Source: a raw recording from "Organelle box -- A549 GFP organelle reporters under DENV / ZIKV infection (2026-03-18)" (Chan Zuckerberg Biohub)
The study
Live human lung adenocarcinoma A549 cells, each well carrying one GFP-tagged organelle marker, are imaged every 6 h under Dengue virus, Zika virus or no infection (two uninfected wells). The archive is a general collection across markers and conditions; nobody chose this field for what it shows.

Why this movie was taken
It is one of nine fields from Dengue well C4 with the ATG101 marker; fields of one well may overlap and are not independent replicates. Left panel: GFP-tagged ATG101, a marker for autophagosome formation sites, as a spinning-disk confocal maximum projection that may not span the whole cell depth (gamma 0.7, fixed contrast, brightest parts can saturate). Right panel: label-free phase of the same field, one plane, reconstructed from brightfield. Scale 0.353 µm per pixel. Only 4 frames, at 0, 6, 12 and 18 h after the first frame; filming began a few hours after virus was added, exact time and dose not given. No channel reports which cells are infected. Cells can move, divide or detach unseen between frames. No correction for bleaching, drift or focus was added. Comparison movies: Zika well D4, uninfected wells A4 and B4.

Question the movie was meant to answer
Do the amount and distribution of GFP-ATG101 signal, and the shape and number of cells, change over 18 h in a Dengue-virus-exposed well, and if so how?

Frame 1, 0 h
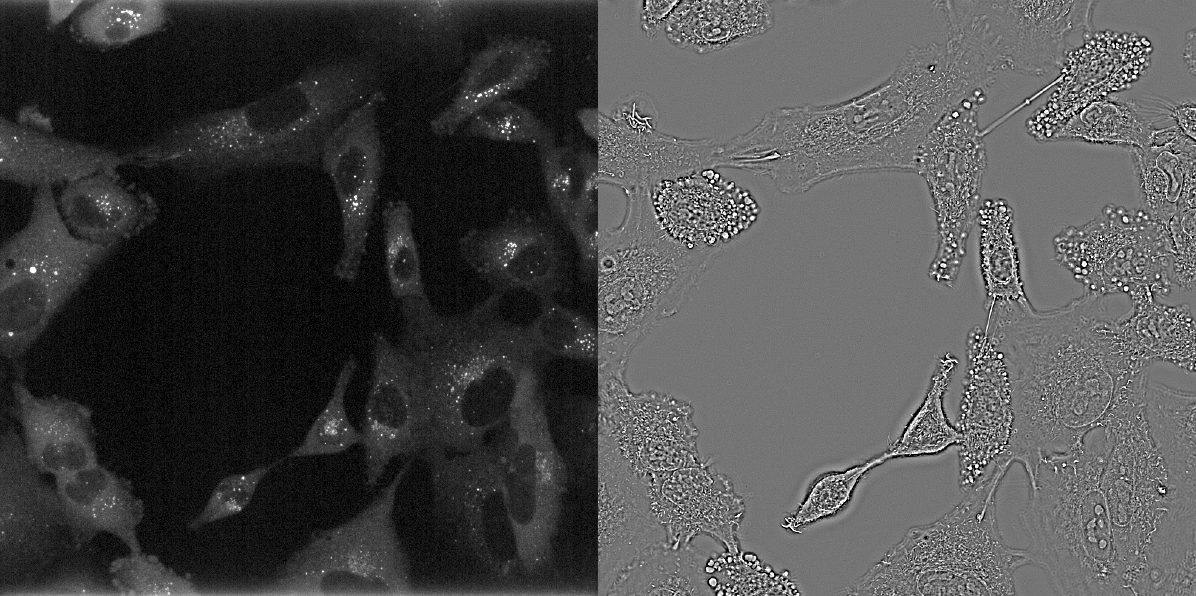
These A549 cells carry a GFP-tagged subunit of the machinery that starts autophagy. ATG101 pairs with ATG13 in the ULK1–FIP200 complex. In other mammalian cells this complex is largely dispersed in the cytosol when nutrients are plentiful, then gathers briefly on ER-associated membrane when an autophagosome is initiated. Dengue virus replicates on remodelled ER and is known to engage autophagy, so the experiment asks whether exposure shifts ATG101 between these pools and whether the cells stay healthy.

A few hours after virus addition, most cells hold both pools: a cytosolic haze that leaves many nuclei darker, and puncta often clustered beside the nucleus. The puncta probably include initiation sites, but the few large, bright bodies, such as those in the cell at the gap's edge, could be aggregates or GFP held in lysosomes. Puncta number alone cannot report autophagic flux.

The culture is sparse and already mixed. Broad, flat, adherent cells sit beside narrow or compact ones whose surfaces are studded with bleb-like protrusions, and thin tethers bridge some neighbours. The blebbing suggests stress or weakened adhesion, but infection status is unknown, so this is the baseline rather than a Dengue effect.

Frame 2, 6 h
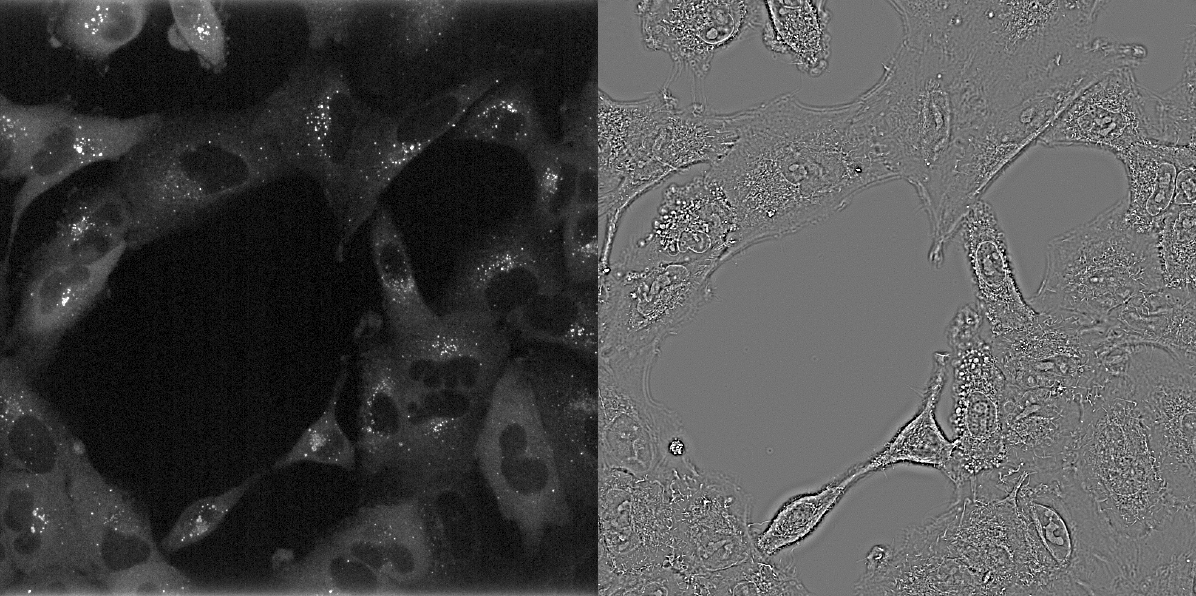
Many of these cells have adhered and flattened over the 6 h rather than deteriorating, and the central gap shrank by about a quarter, mostly along its lower-left rim. Several cells that were studded with blebs, especially on the right side of the culture, now appear as broad, thin sheets in phase, and many margins facing the gap form smooth concave arcs, probably actin bundles under tension between adhesion sites. This weakens my earlier stress reading: much of the blebbing was probably reversible, perhaps incomplete spreading after plating or handling. A few cells still bleb, and the narrow, tethered pair has barely spread.

Cells have probably divided too. To the right of the tethered pair, where one broad cell had a single smooth, oval nucleus, two lobed nuclei now lie side by side, with a separate ATG101 cluster on the far side of each. That mirror arrangement fits a mitosis during the interval, with nuclei that re-formed in lobes, better than chance overlap. No mitotic figure or boundary between the two is visible, so a binucleate cell remains possible.

ATG101 still divides between cytosolic haze and juxtanuclear puncta, with no uniform shift toward initiation sites. A cell on the left rim of the gap, probably the one with large bodies at 0 h, still carries one beside its nucleus. Bodies lasting for hours would fit aggregates or lysosomal GFP better than single initiation events. None of this identifies infected cells.

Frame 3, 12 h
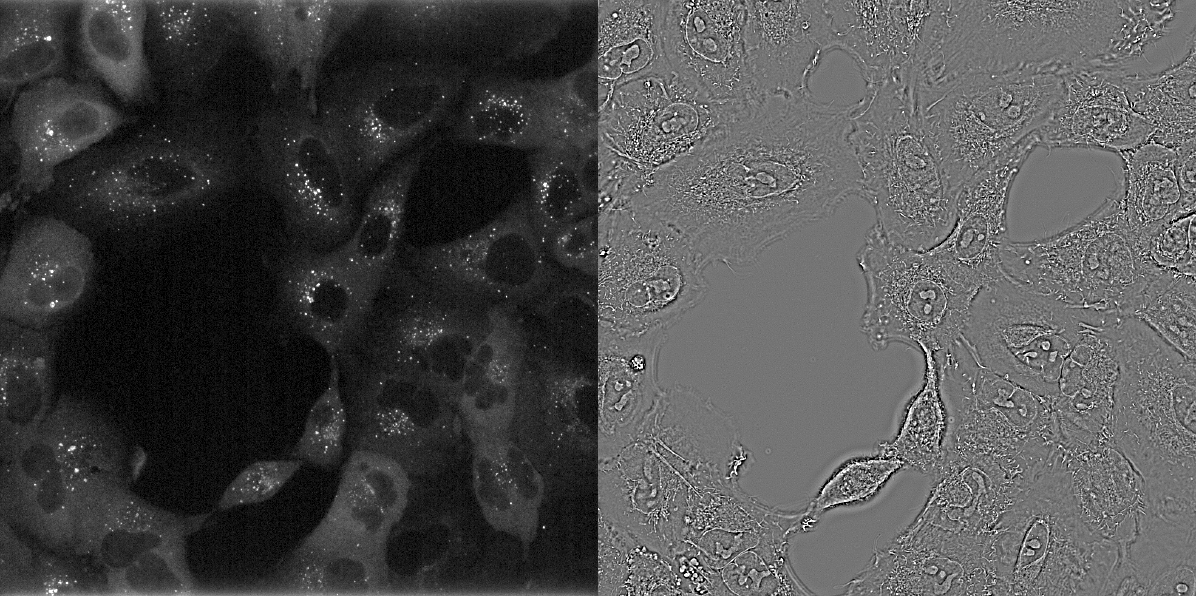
The cells are migrating and spreading into open space, with no sign of widespread rounding or detachment. The gap at the top has narrowed to a small hole. The central gap has lost a further quarter or more of its area, about half of that on its right side, where cells with broad, scalloped margins now stand in place of narrow or blebbed ones. These margins are probably actin-driven lamellipodia. The heavily blebbed cells beside the gap are no longer recognisable as such, which further supports reversible blebbing, although a cell at the lower edge still blebs and the narrow tethered pair remains spindle-shaped despite moving closer together.

Proliferation is adding cells as well. The cell with unusually strong cytosolic GFP and one curved, two-lobed nucleus has been replaced by two equally bright cells meeting at a narrow waist, each with a cluster of nuclear lobes: most likely daughters that separated although their nuclei re-formed abnormally. Beside them, the two lobed nuclei of 6 h now appear to belong to two neighbouring cells, each with its own ATG101 cluster.

ATG101 still occupies both pools. The large flat cell above the gap now has discrete puncta scattered around its nucleus, whereas its neighbours keep tighter juxtanuclear clusters with a few large bodies. Bright puncta per covered area are about a quarter more frequent than at 6 h, while the punctate share of the GFP stays near 8%, so more puncta stand out without bulk recruitment from the cytosol. Flattening or sampling a brief phase of turnover could also contribute.

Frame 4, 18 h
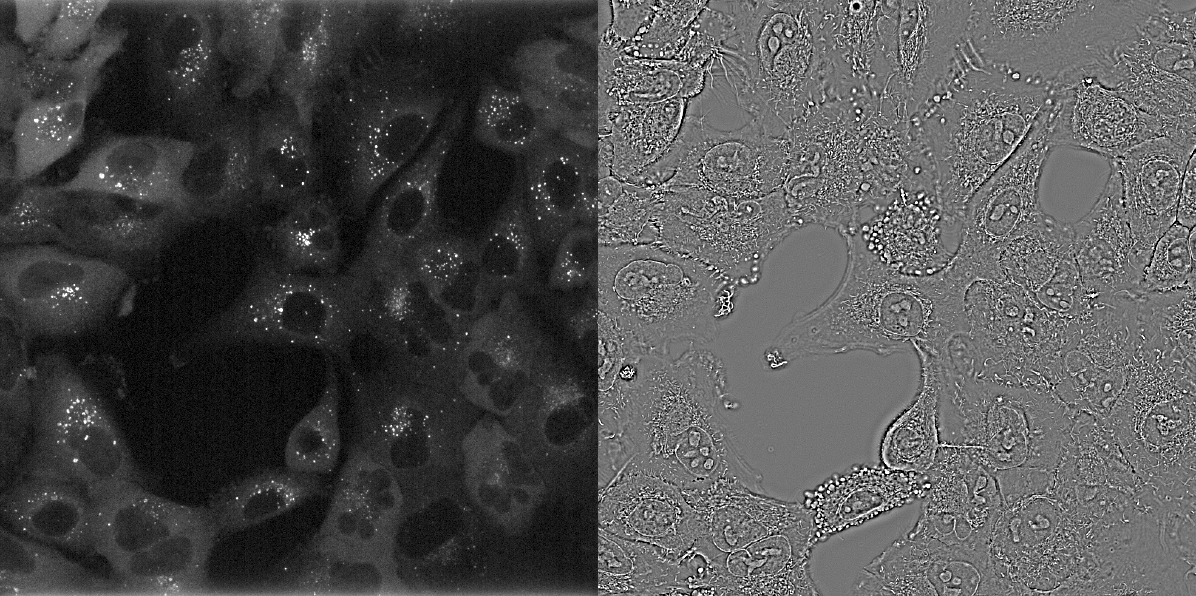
The cells keep closing the central gap, which is now under a third of its starting area, advancing mainly from its left and upper sides, while the cell on its right has polarised, sending a long, tapering protrusion into the open space. Adhesion is preserved overall, with no widespread detachment, but blebbing has returned. A compact cell above the gap and the lower cell of the tethered pair are now studded with rounded protrusions, rows of similar round bodies line several cell borders in the upper half, and the pair's upper cell has become a smooth teardrop. My explanation of delayed spreading after plating therefore looks incomplete. Recurrent cortical contraction, recovery after division, or stress, viral or otherwise, remain possible.

ATG101 still occupies both pools. The compact blebbed cell holds a dense juxtanuclear cluster, but contraction alone could crowd its puncta. The scattered pattern above the gap is no longer evident; cells there have rearranged too much to tell whether initiation subsided. Across the field, bright puncta per covered area are now about half again as frequent as at 0 h, although the total including dim ones is unchanged, so the shift is toward brighter puncta in some cells rather than uniform recruitment.

The two bright neighbours at lower right, probably daughters of one division, both keep multilobed nuclei and are now separated more clearly. That argues for faulty nuclear reassembly or chromosome segregation rather than failed cytokinesis in this pair. Uninfected cells of this collection show similar nuclei, so the lobes alone are not a Dengue sign.

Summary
ATG101 belongs to the ULK1 initiation complex, which in other mammalian cells exchanges between the cytosol and short-lived assemblies on ER-associated membrane. These A549 cells kept both pools throughout: a cytosolic haze and puncta, mostly beside the nucleus. The puncta are mixed in nature, and the largest, which seem to persist for hours in one cell on the gap's left rim, may be aggregates or lysosomal GFP.

At 0 h the culture was sparse, with blebbed, spindle-shaped and flat cells around a wide gap. By 6 h many cells had flattened. By 12 h cells were advancing with broad margins that were probably lamellipodia, and one large cell had puncta scattered around its nucleus. By 18 h the gap was under a third of its starting area and its right-hand cell had polarised, yet a compact cell and one of the tethered pair were blebbing. At least two cells probably divided between frames. The cells therefore stayed adherent, motile and proliferative, while bright puncta became moderately more frequent.

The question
Yes for the changes, not for their cause. Cells covered about 65% of the field at 0 h, then 73%, 84% and 92%. By eye, nuclei-bearing cells rose from roughly 25 to roughly 40, through probable division and perhaps migration. Widespread loss is not seen. Three uninfected fields (two from A4, one from B4) also gained coverage, so spreading and closure are ordinary behaviour here.

The punctate share of ATG101 stayed near 8–9%, and all puncta per covered area hardly changed, but bright ones rose from 5.6 to 8.8 per 1,000 µm². A second Dengue field rose from 5.8 to 8.4 and a Zika field from 5.7 to 7.3, whereas the uninfected fields fell or stayed level (5.9 to 4.5, 7.2 to 6.3, 6.1 to 6.4). This fits a modest response to virus exposure, in line with reports that Dengue induces autophagy [PMC3185800]. It does not establish one: there is one well per virus, few fields, no infection reporter, and a rise per cell that is smaller than per area. More initiation and slower clearance would look alike.

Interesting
Nuclei re-form in lobes in cells that probably divided. One broad cell with an oval nucleus gave way to two lobed nuclei by 6 h, and a bright cell gave way to two multilobed neighbours by 12 h. Both were inferred from position and brightness; neither was caught in mitosis. Uninfected cells show similar nuclei from the start, so Dengue is not needed. Abnormal segregation or nuclear reassembly is likelier than failed cytokinesis in the bright pair. DNA and membrane labels with 10-minute imaging would test this.

Blebbing recurs: it largely faded by 6–12 h and returned at 18 h. The Zika field also blebbed heavily at 18 h, whereas the three uninfected fields did not show such a return. A virus-linked contractile or stress response is possible, but blebbing was already present at 0 h, and the sample is small. Myosin imaging, ROCK inhibition, and caspase and viral-antigen labels would separate causes.

ATG101 puncta repeatedly cluster on one side of the nucleus, even in spread and in uninfected cells, so neither contraction nor infection is required. They may gather near the centrosome and Golgi, or include lysosomal bodies. The pattern is clear, its identity uncertain; co-label FIP200, WIPI2, LAMP1 and pericentrin, and depolymerise microtubules.

